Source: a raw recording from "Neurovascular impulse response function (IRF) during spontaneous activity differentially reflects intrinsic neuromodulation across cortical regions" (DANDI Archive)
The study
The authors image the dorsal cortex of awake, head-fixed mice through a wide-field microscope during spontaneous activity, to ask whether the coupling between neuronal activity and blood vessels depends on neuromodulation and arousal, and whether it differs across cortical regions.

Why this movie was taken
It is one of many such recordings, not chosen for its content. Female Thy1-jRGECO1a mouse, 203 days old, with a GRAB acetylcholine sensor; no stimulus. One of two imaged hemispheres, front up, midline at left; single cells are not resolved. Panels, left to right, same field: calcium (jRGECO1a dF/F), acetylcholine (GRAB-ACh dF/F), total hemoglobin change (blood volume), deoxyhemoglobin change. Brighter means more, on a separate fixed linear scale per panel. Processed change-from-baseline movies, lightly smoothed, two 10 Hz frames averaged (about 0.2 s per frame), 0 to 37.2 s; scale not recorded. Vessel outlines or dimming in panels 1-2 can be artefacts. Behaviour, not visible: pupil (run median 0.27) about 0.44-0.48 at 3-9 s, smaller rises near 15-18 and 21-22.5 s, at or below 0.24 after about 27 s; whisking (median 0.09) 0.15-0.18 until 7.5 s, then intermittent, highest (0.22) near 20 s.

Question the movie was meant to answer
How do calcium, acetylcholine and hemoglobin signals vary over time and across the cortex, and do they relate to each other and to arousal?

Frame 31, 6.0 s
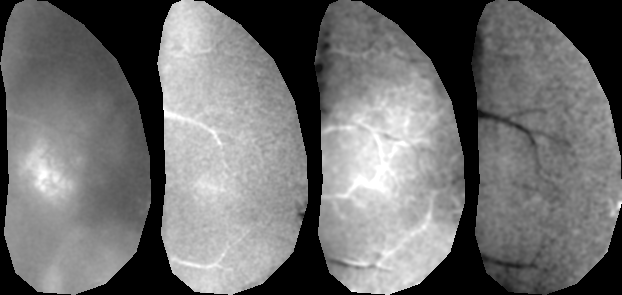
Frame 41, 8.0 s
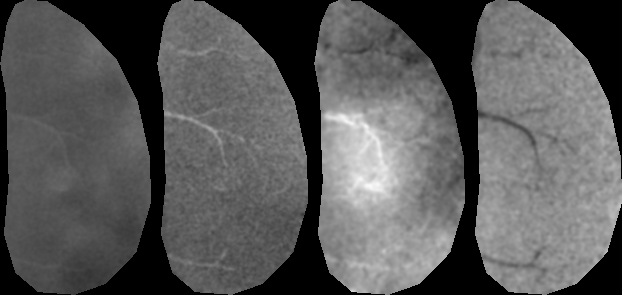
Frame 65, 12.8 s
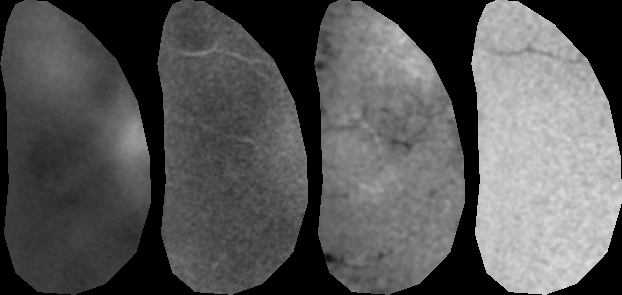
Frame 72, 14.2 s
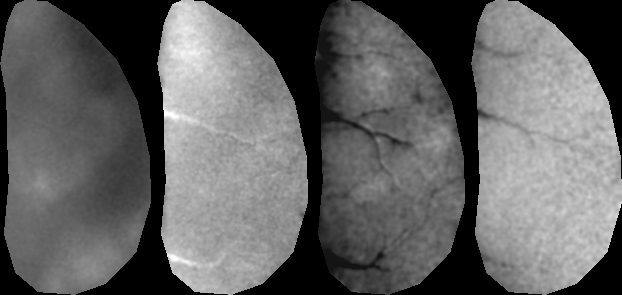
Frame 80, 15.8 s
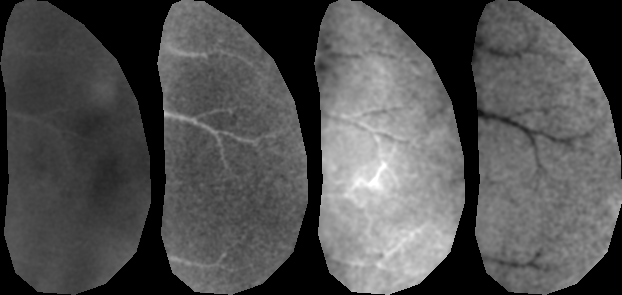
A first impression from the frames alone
The strongest local blood-volume surge has no matching local deoxyhemoglobin dip. Seen: at 5.2-7.4 s blood volume over the medial focus reaches the top of its display, and at 15.6-15.8 s a compact excess returns. Tissue deoxyhemoglobin there is not visibly lower than in surrounding cortex; its fall is cortex-wide and local contrast is confined to veins. It is already recovering while local volume still climbs towards 7.4 s. Established: functional hyperemia normally lowers deoxyhemoglobin where volume rises. Inference: high local oxygen use may cancel the washout, the late volume may be partly venous pooling, or the washout may be mostly systemic. Errors in spectral unmixing could also hide a local dip.

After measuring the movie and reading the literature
Local blood surge, cortex-wide oxygenation rise
In an aroused mouse, blood volume rose most over one patch of cortex while deoxygenated blood fell almost equally everywhere; a shallow local dip is probably there too, but small, partly hidden by signal artefacts and compressed by the display, and widespread oxygenation with regional blood volume is already known in running mice.

The boldest claim kept: in 6 of 6 recordings, deoxyhemoglobin moves almost as one cortex-wide signal (90-96% of its variance), while blood volume is more regional. What does not hold is that strong local volume rises lack a local deoxyhemoglobin dip: 21 of 24 strong foci across the six recordings have lower deoxyhemoglobin than their surround, and 10 of 24 clearly so. The tests that would settle cause, breathing, arterial oxygen and flow, cannot be run on these files.

In this movie the mouse whisked until about 7.5 s, its pupil widened, and a medial patch became strongly active. Volume there exceeded its near surround by up to 1.42 uM, while deoxyhemoglobin contrast stayed within 0.12 uM of zero from 2.6 to 7.6 s. The cortex-wide fall was deepest at 2.2 s and local volume peaked more than five seconds later. The picture was thus fairly described.

A shallow dip probably exists nonetheless. Background-corrected deoxyhemoglobin falls about 0.17 uM per uM of volume, or 0.11-0.12 when shared noise is avoided. At the core it reaches -0.24 uM at 7.8-8.4 s, within the spread of random placements. Moving the centre laterally gives a deeper dip (ratio -0.31). Only one other recording holds a comparable large focus with little dip; in the other four the slope is uncertain at a 1 s lag.

The map itself limits the question. Straight bands, a stripe beside the focus and patches that jump by 1.67 uM in one frame are absent from volume and mirrored in oxyhemoglobin, pointing to the red channel (inference). The wide display range also makes 0.2 uM only about six grey levels.

Of the reader's explanations, mostly systemic washout fits best. The uniform fall tracks whisking in 5 of 5 recordings with behaviour, but pupil in only 2 of 5. Locomotion is known to raise oxygenation in regions with and without increased blood volume, through breathing (PMC6893036); that link is inferred here. Late venous pooling is unlikely because late added blood is oxygenated, though earlier and later windows are less clear. Cancellation by oxygen use is hinted at by small positive calcium terms in all six recordings but is too small and did not recur clearly.

The study's paper was not found; its archive abstract does not report this. What remains is a known separation of regional volume from widespread oxygenation, and a caution against reading oxygen use from such maps.

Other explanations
(a) Artefact or geometry of the 625-nm-derived HbR: about 40% as a substantial contributor, 15% as the main cause. For: bands, one-frame jump, patches in HbR mirrored in HbO but not HbT; placement null is widest in the two large movement events (SD 0.21 and 0.31 v 0.04-0.20 elsewhere). Against: sharp veins; dips detected in 10 of 24 foci. 
(b) High local oxygen use cancels the washout (under 10%). For: HbR contrast +0.14 uM at 1.6-2.4 s as calcium rises, and -0.24 at 7.8-8.4 s after it ends; positive calcium term in 6 of 6 movies (+0.010 to +0.026 uM per %). Against: the term is tiny (at most 0.08 uM at 5% focal contrast), the early positive value belongs to a broad posterior patch, and the late value is within placement spread. 
(c) Late venous pooling (under 10%). At 7.2-8.4 s the added blood is oxygenated: HbO excess 1.52-1.61 v HbT 1.42-1.38 uM over the ring, and equal over far cortex. Against this argument: HbO excess is less than HbT excess early and in later events (0.23 v 0.37 at 1.6 s; 0.42 v 0.57 at 19.6 s; 1.13 v 1.45 over far cortex at 15.2 s), although HbO inherits the HbR patches. 
(d) Pathlength error (under 5% as the main cause). Halving or doubling either pathlength leaves 6.6-8.4 s at -0.14 to -0.15; 5.6-6.4 and 15.2-16.2 s range -0.07 to +0.24, so those windows are parameter-sensitive, yet never a strong dip (extinction values approximate, from general knowledge). 
(e) jRGECO1a leakage at 525 nm (under 5%): would lower apparent HbT; the system paper reports negligible spectral crosstalk.

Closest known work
Nearest: PMC6893036 (opened): in awake head-fixed mice, locomotion raises oxygenation similarly in frontal and forelimb/hindlimb cortex although blood volume and flow rise only in the latter; it persists without vasodilation and follows respiration. Same: regional volume, widespread oxygenation, tied to movement. Differs: averaged locomotion and oxygen probes; here spontaneous whisking episodes, single-event maps and a calcium focus. Left as new: only that description in this preparation, not a new phenomenon. 
PMC5003860 (opened): principles of green/red hemoglobin mapping in awake mice; pathlength and scatter affect HbR and apparent initial dips; its Fig. 1 caption describes stimulus HbT/HbO/HbR maps. No spontaneous mismatch in the passages read. 
PMC11177117 (opened): same laboratory microscope; see above. 
PMC9010417 and PMC4517464 (not opened, search results only): hemodynamics in awake mice with locomotion or stimulation.

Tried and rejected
Visual median-subtracted maps and focus-minus-far HbR contrast (-0.36 to +0.66 uM) were rejected because they follow patches elsewhere in the field. The band-pass event finder placed the core lateral to the calcium focus, so a check used a fixed HbT core; the automatic finder of a check again chose a lateral centre and gave a stronger dip (ratio -0.31), so the answer depends on placement. Zero-lag slopes alone were rejected as proof, since HbT contains HbR and shares its noise: they shrink with lag in all 6 movies. A pupil-driven account was rejected as general (2 of 5). 
Could the processing have produced it? Two-frame averaging and 1.5 px smoothing cannot erase a patch tens of pixels wide; HbT clipping lowers the mismatch; the wide HbR display range does help make a shallow dip invisible; the clip is 37 s, chosen from the half of the run with most pupil variation, so frequency cannot be inferred; the authors' unmixing and any unrecorded filtering cannot be checked, since raw 525/625 images were not available.

